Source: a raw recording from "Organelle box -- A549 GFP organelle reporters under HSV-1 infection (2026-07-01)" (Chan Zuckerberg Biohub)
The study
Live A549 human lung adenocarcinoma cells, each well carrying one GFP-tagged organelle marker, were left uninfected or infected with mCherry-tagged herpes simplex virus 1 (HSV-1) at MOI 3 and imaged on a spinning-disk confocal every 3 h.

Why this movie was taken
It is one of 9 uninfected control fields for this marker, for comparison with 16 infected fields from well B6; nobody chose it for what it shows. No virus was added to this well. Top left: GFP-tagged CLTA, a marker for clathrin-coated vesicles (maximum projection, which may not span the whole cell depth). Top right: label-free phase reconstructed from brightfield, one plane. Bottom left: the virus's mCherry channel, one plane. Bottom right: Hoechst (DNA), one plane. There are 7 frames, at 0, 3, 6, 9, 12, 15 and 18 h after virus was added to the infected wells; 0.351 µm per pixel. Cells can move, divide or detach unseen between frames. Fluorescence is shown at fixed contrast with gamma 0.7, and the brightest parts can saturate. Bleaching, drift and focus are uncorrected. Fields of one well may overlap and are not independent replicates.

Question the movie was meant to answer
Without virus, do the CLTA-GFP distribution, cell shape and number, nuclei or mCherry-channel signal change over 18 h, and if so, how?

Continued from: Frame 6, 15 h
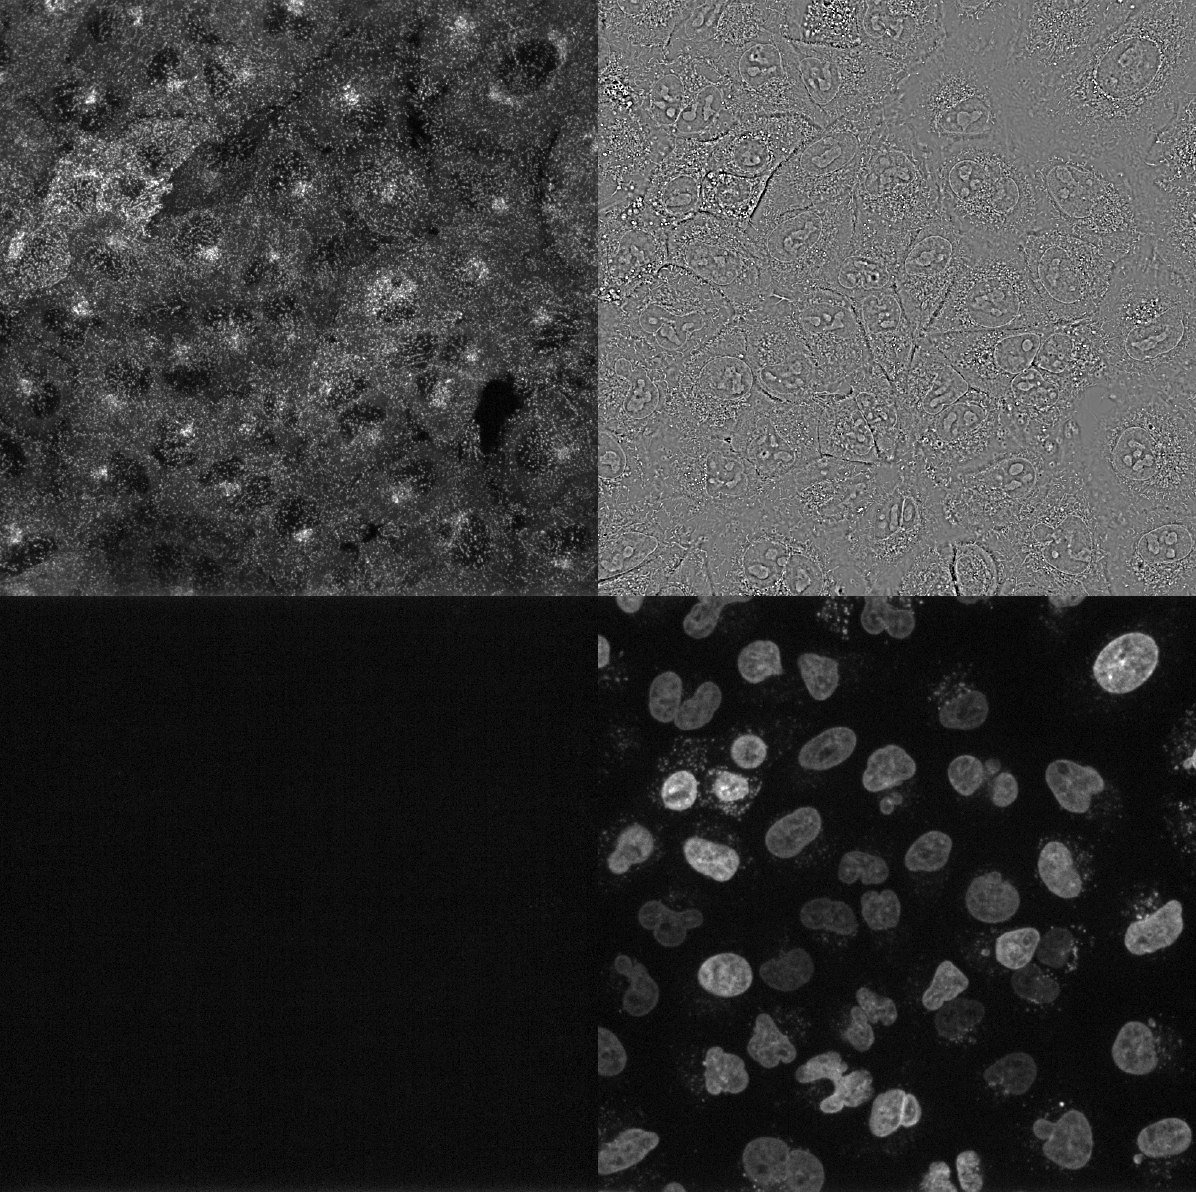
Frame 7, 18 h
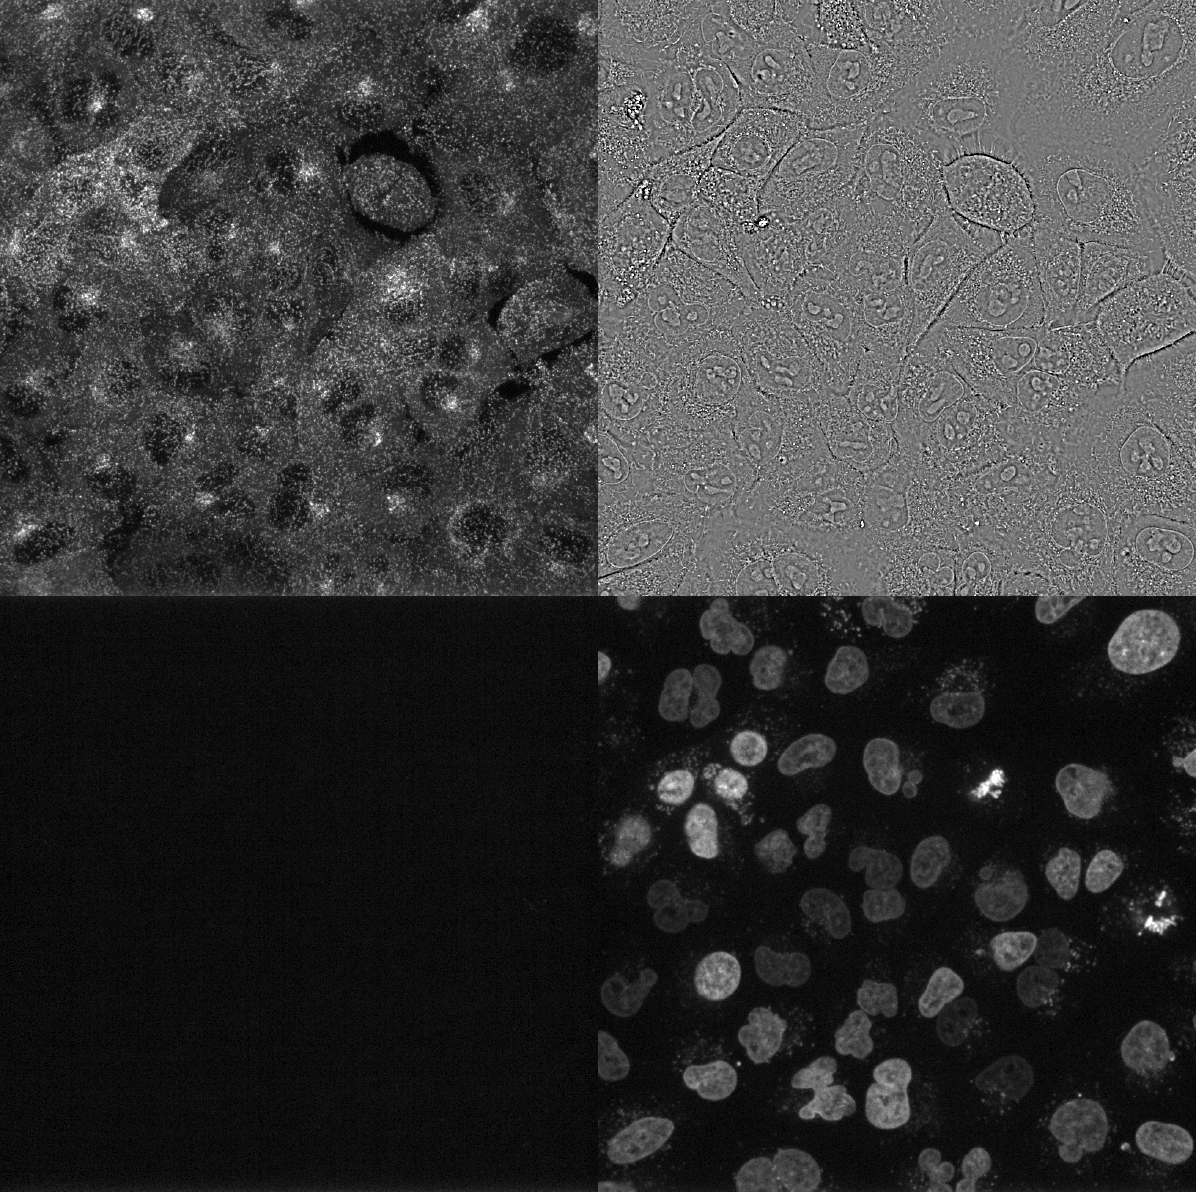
Cells keep dividing at the last time point, and one with a badly misshapen nucleus has entered mitosis. At the upper right, the nucleus that was two rounded bodies plus a smaller one at 15 h has been replaced by a single irregular mass of condensed chromosomes, probably prometaphase or a poorly ordered metaphase. Such fragmentation therefore did not block mitotic entry. Its body has rounded onto retraction fibres, with CLTA-GFP puncta but no juxtanuclear cluster.

At the right edge, another cell has condensed its chromosomes into a large and a small group about 9 µm apart. A smooth CLTA-GFP patch lies between them, probably clathrin on the spindle, as at 12 h. The groups could be a tilted anaphase cut by the focal plane, misaligned chromosomes, uneven segregation or a multipolar spindle; one plane cannot decide. Two other nuclei have become smaller pairs, probably unseen divisions. The C-shaped and two-lobed nuclei persist.

Neighbours have nearly closed the old right gap, while new gaps border the mitotic cells. Over 18 h without virus, cells multiplied and crowded, interphase CLTA organization persisted, and mCherry never rose above background.

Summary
These A549 cells keep growing, dividing and trafficking without virus. At 0 h they form an island with open gaps (about a quarter of the field), and CLTA-GFP marks scattered puncta plus juxtanuclear clusters, probably trans-Golgi and endosomal coats. Cells spread and divide into the gaps, making a nearly continuous sheet by 15 h (under 1% bare). The gaps at 18 h mainly border two rounded mitotic cells.

Mitosis reshapes both adhesion and trafficking compartments. Cells contract onto retraction fibres and lose the compact juxtanuclear CLTA cluster (3, 9, 12 and 18 h). Clusters are again seen beside daughter nuclei one frame later at 12 and 15 h. This fits the mitotic Golgi dispersal and reassembly known in other cells, although rounding also changes the projection. In two mitotic cells (12 and 18 h) a smooth CLTA patch overlaps or lies between the chromosomes, probably the spindle pool of clathrin known from other cells (PMC2994903).

Chromosome segregation is probably often imperfect. DNA spans separating masses at 3 h, when trailing arms could explain it, and more convincingly at 6 h. Lobed nuclei and small DNA bodies are present from 0 h, and in other control fields too; a knobbly nucleus at the 3 h anaphase site persists from 6 to 18 h while changing shape.

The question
Yes for cells and nuclei. Visible nuclei, including cut-off ones, rise from about 40 to nearly 60 by eye, through division and possibly migration. Spread cells become crowded, and nuclei change number, size and shape. CLTA-GFP hardly changes: over cell-covered area its mean falls about 7% and puncta density about 5%, with falls of 1–5% and about 5% in two other fields of this well. Cluster half-width falls only from about 2.3 to 2.1 µm, by 9 h, too little to separate from focus. Only mitosis visibly disperses the clusters. mCherry never rises above background.

This movie answers clearly for mCherry and growth (0, 9, 18 h), and fairly well for CLTA. Fields of one well cannot set the control range, and 3 h intervals hide most divisions and any deaths.

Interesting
1. Nuclei with several lobes or apparent fragments still entered mitosis (0 to 3 h, 15 to 18 h). Malformation may therefore pass through repeated faulty divisions. Mitotic entry is fairly certain; inheritance is not. Hoechst and light could add errors. Test with lamin and H2B markers, minute-scale 3D imaging and a dye-free control.

2. Three compact, CLTA-bright cells at left keep small, mostly round nuclei and apparently do not divide from 3 to 18 h while neighbours do. They could be quiescent, stressed, or simply slow-cycling. Their persistence is fairly sure, but identity across frames is inferred. Test with a FUCCI cell-cycle reporter, EdU and CLTA measured against cell volume.

3. The large upper-right nucleus grows in outline from about 330 to 460 µm², mostly after 6 h, without visible division. Its summed in-plane Hoechst is the same at 0 and 18 h, which favours flattening or swelling, but other nuclei dim by about a third, so DNA gain in long S or G2 phase or polyploidy is not excluded. The enlargement is clear if it is one nucleus; the cause is unknown. Test with integrated DNA content, nuclear volume and longer tracking.

